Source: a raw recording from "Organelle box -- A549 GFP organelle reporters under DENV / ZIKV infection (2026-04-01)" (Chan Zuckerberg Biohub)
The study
Live A549 human lung adenocarcinoma cells, each well carrying one GFP-tagged organelle marker, were imaged in 3D on a spinning-disk confocal, uninfected or after dengue or Zika virus was added. With this marker there are 18 dengue fields (wells A3, A4), 17 Zika (A5, A6) and 18 uninfected (A1, A2).

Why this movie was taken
It is one of many fields collected to compare organelles across conditions over time, and was not chosen for what it shows. This is a dengue field, well A3. Left: GFP-SEC61B, marking endoplasmic reticulum, as a maximum projection that may not span the cells' whole depth; gamma 0.7, fixed contrast, brightest parts can saturate. Right: label-free phase, one plane, reconstructed from brightfield. Four frames, 0, 6, 12 and 18 h after the first; filming began a few hours after virus was added, exact delay and dose not given. Scale 0.352 µm per pixel. No channel reports which cells are infected. Cells can move, divide or detach unseen between frames. Bleaching, drift and focus are uncorrected; fields of one well may overlap and are not independent replicates.

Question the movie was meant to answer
Do the distribution and brightness of the ER marker, and the cells' shape and number, change over 18 h in a dengue-exposed well, and how does this compare with uninfected and Zika wells?

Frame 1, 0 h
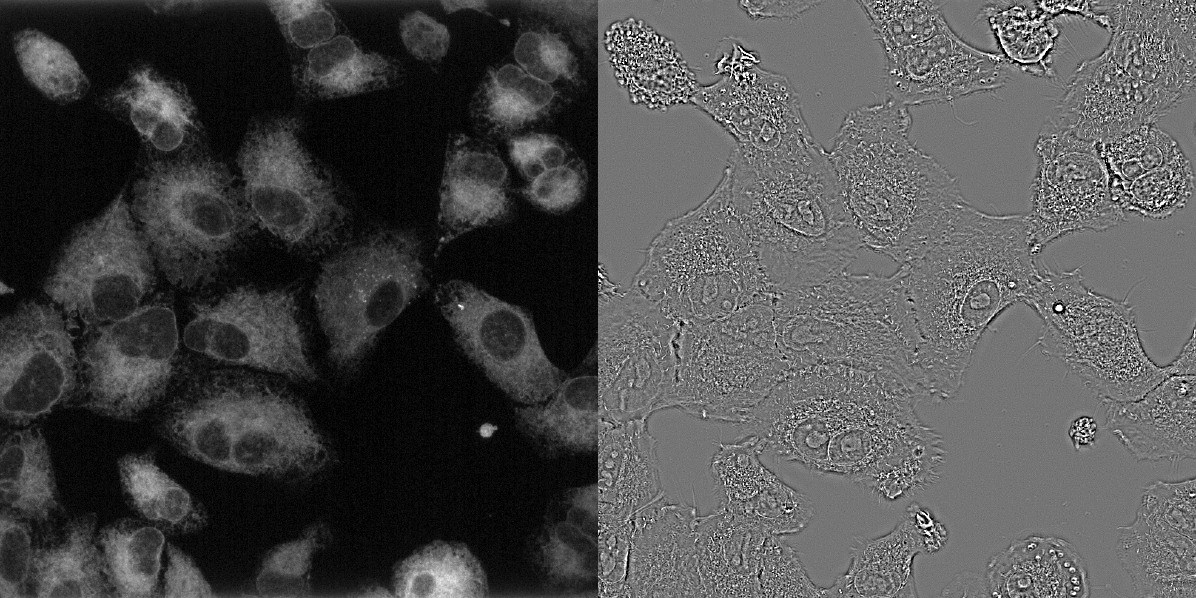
These A549 cells carry GFP on SEC61B, a small tail-anchored subunit of the Sec61 translocon, so the marker traces the ER membrane where secretory and membrane proteins are made. That membrane is continuous with the nuclear envelope, which explains the thin rim of signal around the dark nuclei. Dengue depends on this organelle: in other work its polyprotein is translated and inserted through Sec61, its RNA is copied in invaginated ER membrane pockets, and new virions bud into the ER lumen. The experiment asks whether that takeover reshapes the ER or harms the cells over 18 h.

For now most cells look intact. Their ER is dense beside the nucleus and loosens into a lacy network toward the edges, and phase shows flat, spread cells in contact with neighbours, with open substrate between groups. Several nuclei are lobed or paired, which can occur in this cancer line without virus. The brighter, compact cells probably pack more ER into a thicker body, so brightness alone does not mean more ER per cell. One small, bright, granular body lies apart and is probably a dying cell or fragment. A few cells hold bright ER-marker puncta, but no large perinuclear aggregate stands out. Virus is already present, so this is an early reference rather than an uninfected baseline, and infected cells cannot be identified.

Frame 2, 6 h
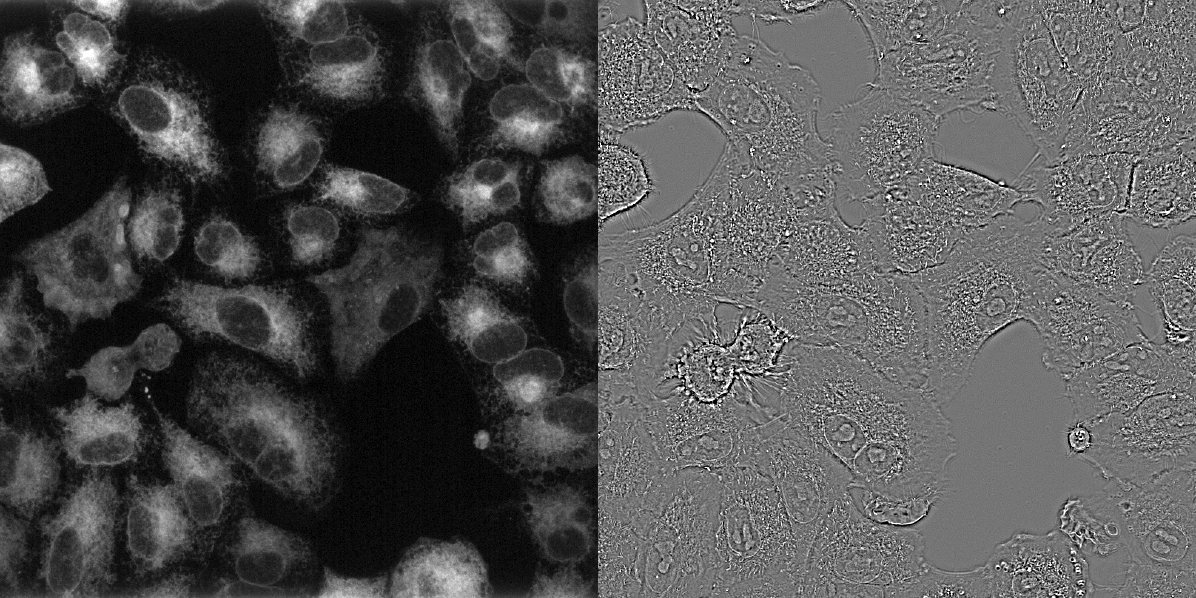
Over these six hours the layer has filled in, and in many cells the ER has gathered into a dense cap on one side of the nucleus, with a lacy fringe beyond it. More and smaller cells now sit where a few broad ones lay, and open substrate has shrunk from about a quarter of the field to a tenth. Division probably contributed, as may migration. Two joined, rounded bodies with spiky retraction fibres are probably daughters finishing division, although a dying cell is possible. So the population is not collapsing.

The caps may reflect compact cells crowding ER around the centrosome, often beside an indented nucleus. Uninfected fields at the same hour also contain one-sided caps and lobed nuclei, so neither is a sign of infection by itself. The brightest, most compact caps are already commoner here, which would fit early dengue remodelling but does not prove it.

One flat cell looks different: its ER signal is smooth, its nuclear rim is faint, and bright SEC61B-rich bodies line one edge. A second flat cell, punctate earlier, is also dim and smooth. Infection could rearrange ER this way, but an uninfected field also holds dim, smooth cells, so stress or low marker expression fits as well.

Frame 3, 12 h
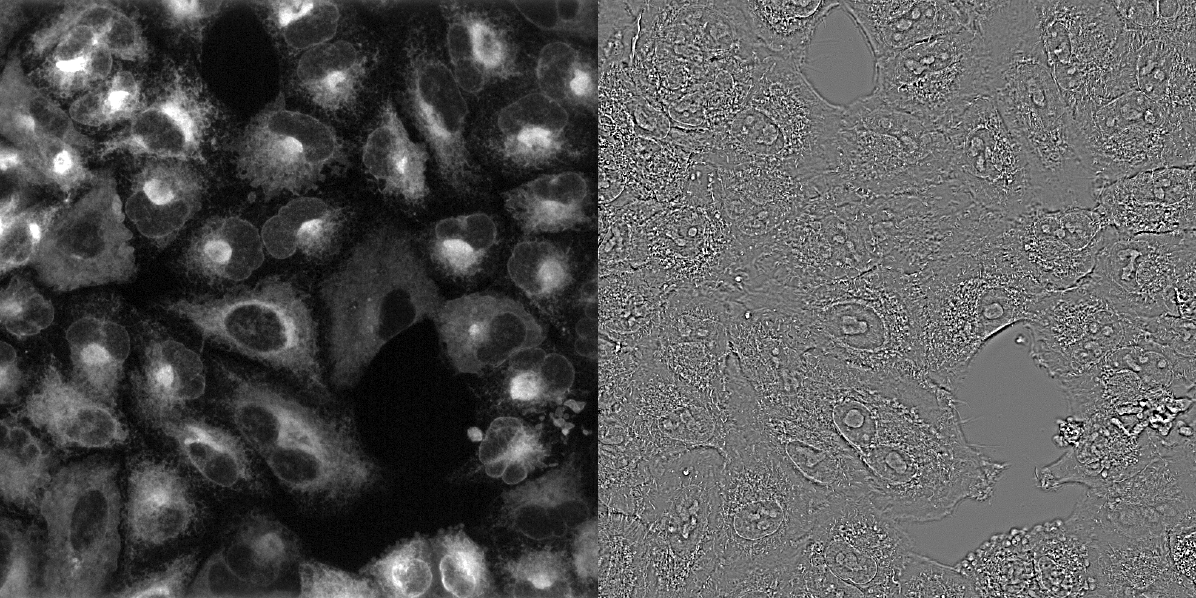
In most cells the ER has now condensed from the broad caps of 6 h into a compact, bright mass beside the nucleus, often seated in an indentation, with only sparse reticulum beyond it. Crowding alone is a poor explanation. The layer did become denser, with open substrate halved again to about 5% of the field, yet an uninfected field that closed its gaps further by this hour kept a lacy ER with almost no such masses. Other dengue fields, in this well and another, form them by the same time.

In other work, dengue and Zika concentrate ER beside the nucleus into compartments where the virus replicates, and in Zika infection these multiply from about 16 h (PMC10754076). Widespread infection is therefore the likeliest cause, although ER stress set off by the virus could contribute and no signal here marks infected cells. The kidney-shaped and lobed nuclei are weaker evidence, because uninfected cells have them too.

The two smooth, dim flat cells form no such mass, and one has lost most of its SEC61B-rich bodies. One large cell instead keeps a perinuclear ring, thickest on one side, and the binucleate cell has begun to gather ER between its nuclei. Two spread cells, each with a mass, occupy the place of the rounded pair, which fits daughters that have respread. Blebbed fragments near the remaining gap suggest a local death, but the layer is largely intact.

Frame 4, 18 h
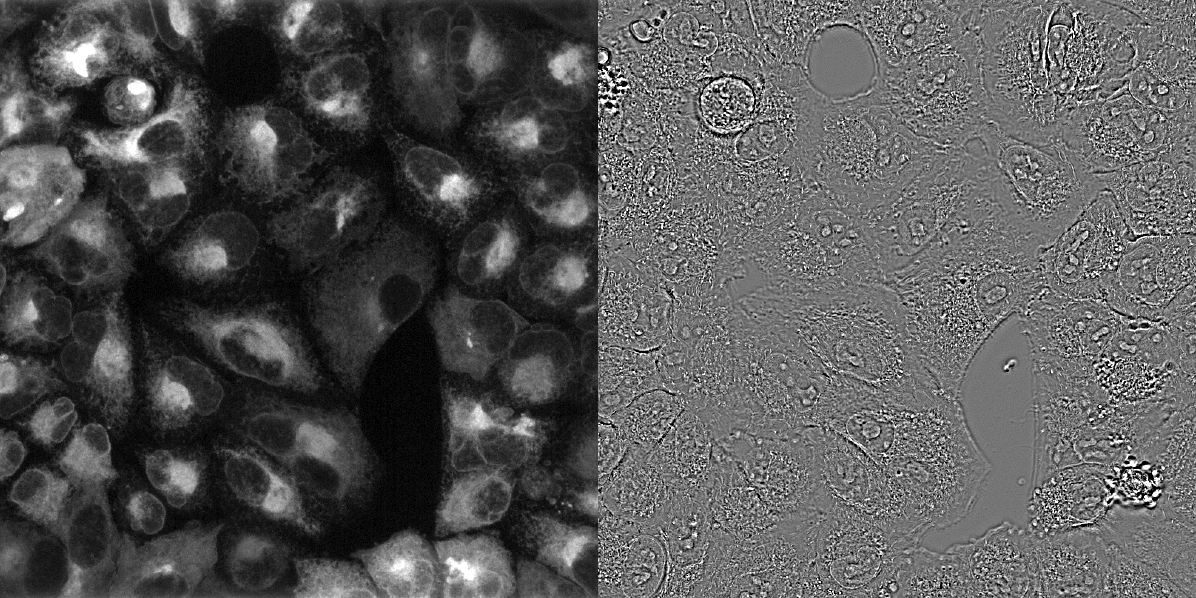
Late in the series, perinuclear ER condensation has largely levelled off and is completing in slower cells. The large cell that kept a perinuclear ring at 12 h now holds a broad, SEC61B-rich mass along one side of its nucleus. The mass overlaps the nuclear outline, so it may dent the nucleus or lie above or below it. The binucleate cell has turned the diffuse brightening between its nuclei into a smooth, dense mass. Such staggered timing would fit cells infected at different times, but gradual stress remains possible. Most other cells retain their masses, and the number of bright masses in the field has barely changed in six hours.

The dim, smooth flat cell beside the gap still lacks one, with only a faint haze near its nucleus. Where the other smooth flat cell lay, a cell with a lobed nucleus now shows a clear nuclear rim and a diffuse cap. It may be the same cell.

Damage stays scattered. One cell has rounded up with its ER in a bright clump, so it is probably dying, though mitosis is not excluded, and refractile debris persists near the gap. Neighbours are still spreading into that gap, so ER reorganisation has clearly outpaced cell loss. Uninfected fields at this hour still have mostly lacy ER, while other dengue fields show the same masses, which makes dengue exposure the likely driver, although infection of individual cells is unconfirmed.

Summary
SEC61B sits in the ER membrane, where proteins enter the secretory pathway and where, in other work, dengue makes its proteins, copies its RNA and assembles virions. At 0 h most cells carry a lacy ER that is densest beside the nucleus and continuous with the nuclear rim. By 6 h more, smaller cells occupy the field, probably through division and migration, and many gather their ER into a one-sided juxtanuclear cap. By 12 h most of these caps have become compact, bright masses, often seated in indented or lobed nuclei, with sparse reticulum beyond. At 18 h the masses persist at about the same number. A large cell with only a perinuclear ring at 12 h has gained one, and a binucleate cell has finished condensing ER that was gathering between its nuclei, so timing varies between cells. One dim, smooth flat cell never forms one. Cells keep spreading, narrowing the gaps, while rounding and debris stay local. The pattern matches the perinuclear ER compartments in which dengue and Zika replicate (PMC10754076), and uninfected fields largely lack it. ER stress may contribute, and no signal identifies infected cells.

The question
The distribution changes clearly. SEC61B shifts from a spread network (0 h) through caps (6 h) to dense perinuclear masses (12 and 18 h); bright compact masses rise from about 8 to 22, then stay near 42. Local brightness rises, but projection, saturation and cell thickness prevent reading this as more ER per cell. By rough count, cells rise from about 30 to the mid-40s by 6 h and just over 50 by 12 h, and then hold. Open substrate falls from about 27% to 3%, with no widespread loss.

By the same measure, two uninfected fields from separate wells hold only 6 bright masses each at 12 h and 11 and 14 at 18 h, although both layers also fill in. Two other dengue fields, one from this well and one from another, reach 40 to 60. Filling in and lobed nuclei are therefore shared with controls, while widespread compact masses go with dengue exposure. One Zika field from one well is intermediate, with masses appearing in some cells and about 33 by 18 h, mostly dimmer. These are few fields and wells, so dose, timing and well effects remain open, and an infection readout is still needed.

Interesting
1. Many ER masses sit in nuclear concavities. Uninfected cells also have lobed nuclei, so the mass may settle into an existing hollow rather than make it. Vimentin gathers at the concavity of misshapen cancer nuclei (PMC11647624), and dengue and Zika draw it into a cage (PMC12968617). In Zika-infected cells the growth and motion of ER compartments did not need microtubules (PMC10754076), so imaging vimentin and lamin in 3D, with and without vimentin, is the better test. The association is clear, the cause is not.

2. Some masses look smooth or blocky at 18 h. They could be viral membrane compartments or stacked ER promoted by the tag. The uninfected fields carry the same tag and have few bright masses, so the tag alone is unlikely to explain them. Electron microscopy of the same cells, with staining for NS3 and double-stranded RNA, would decide.

3. One flat cell, punctate at 0 h, stays dim, smooth and free of a mass through 18 h. It may have escaped infection, or have low or mislocalised marker, as dim cells also occur without virus. Its persistence is fairly secure, the explanation speculative. Staining it for viral antigen and an endogenous ER protein such as calnexin would tell.

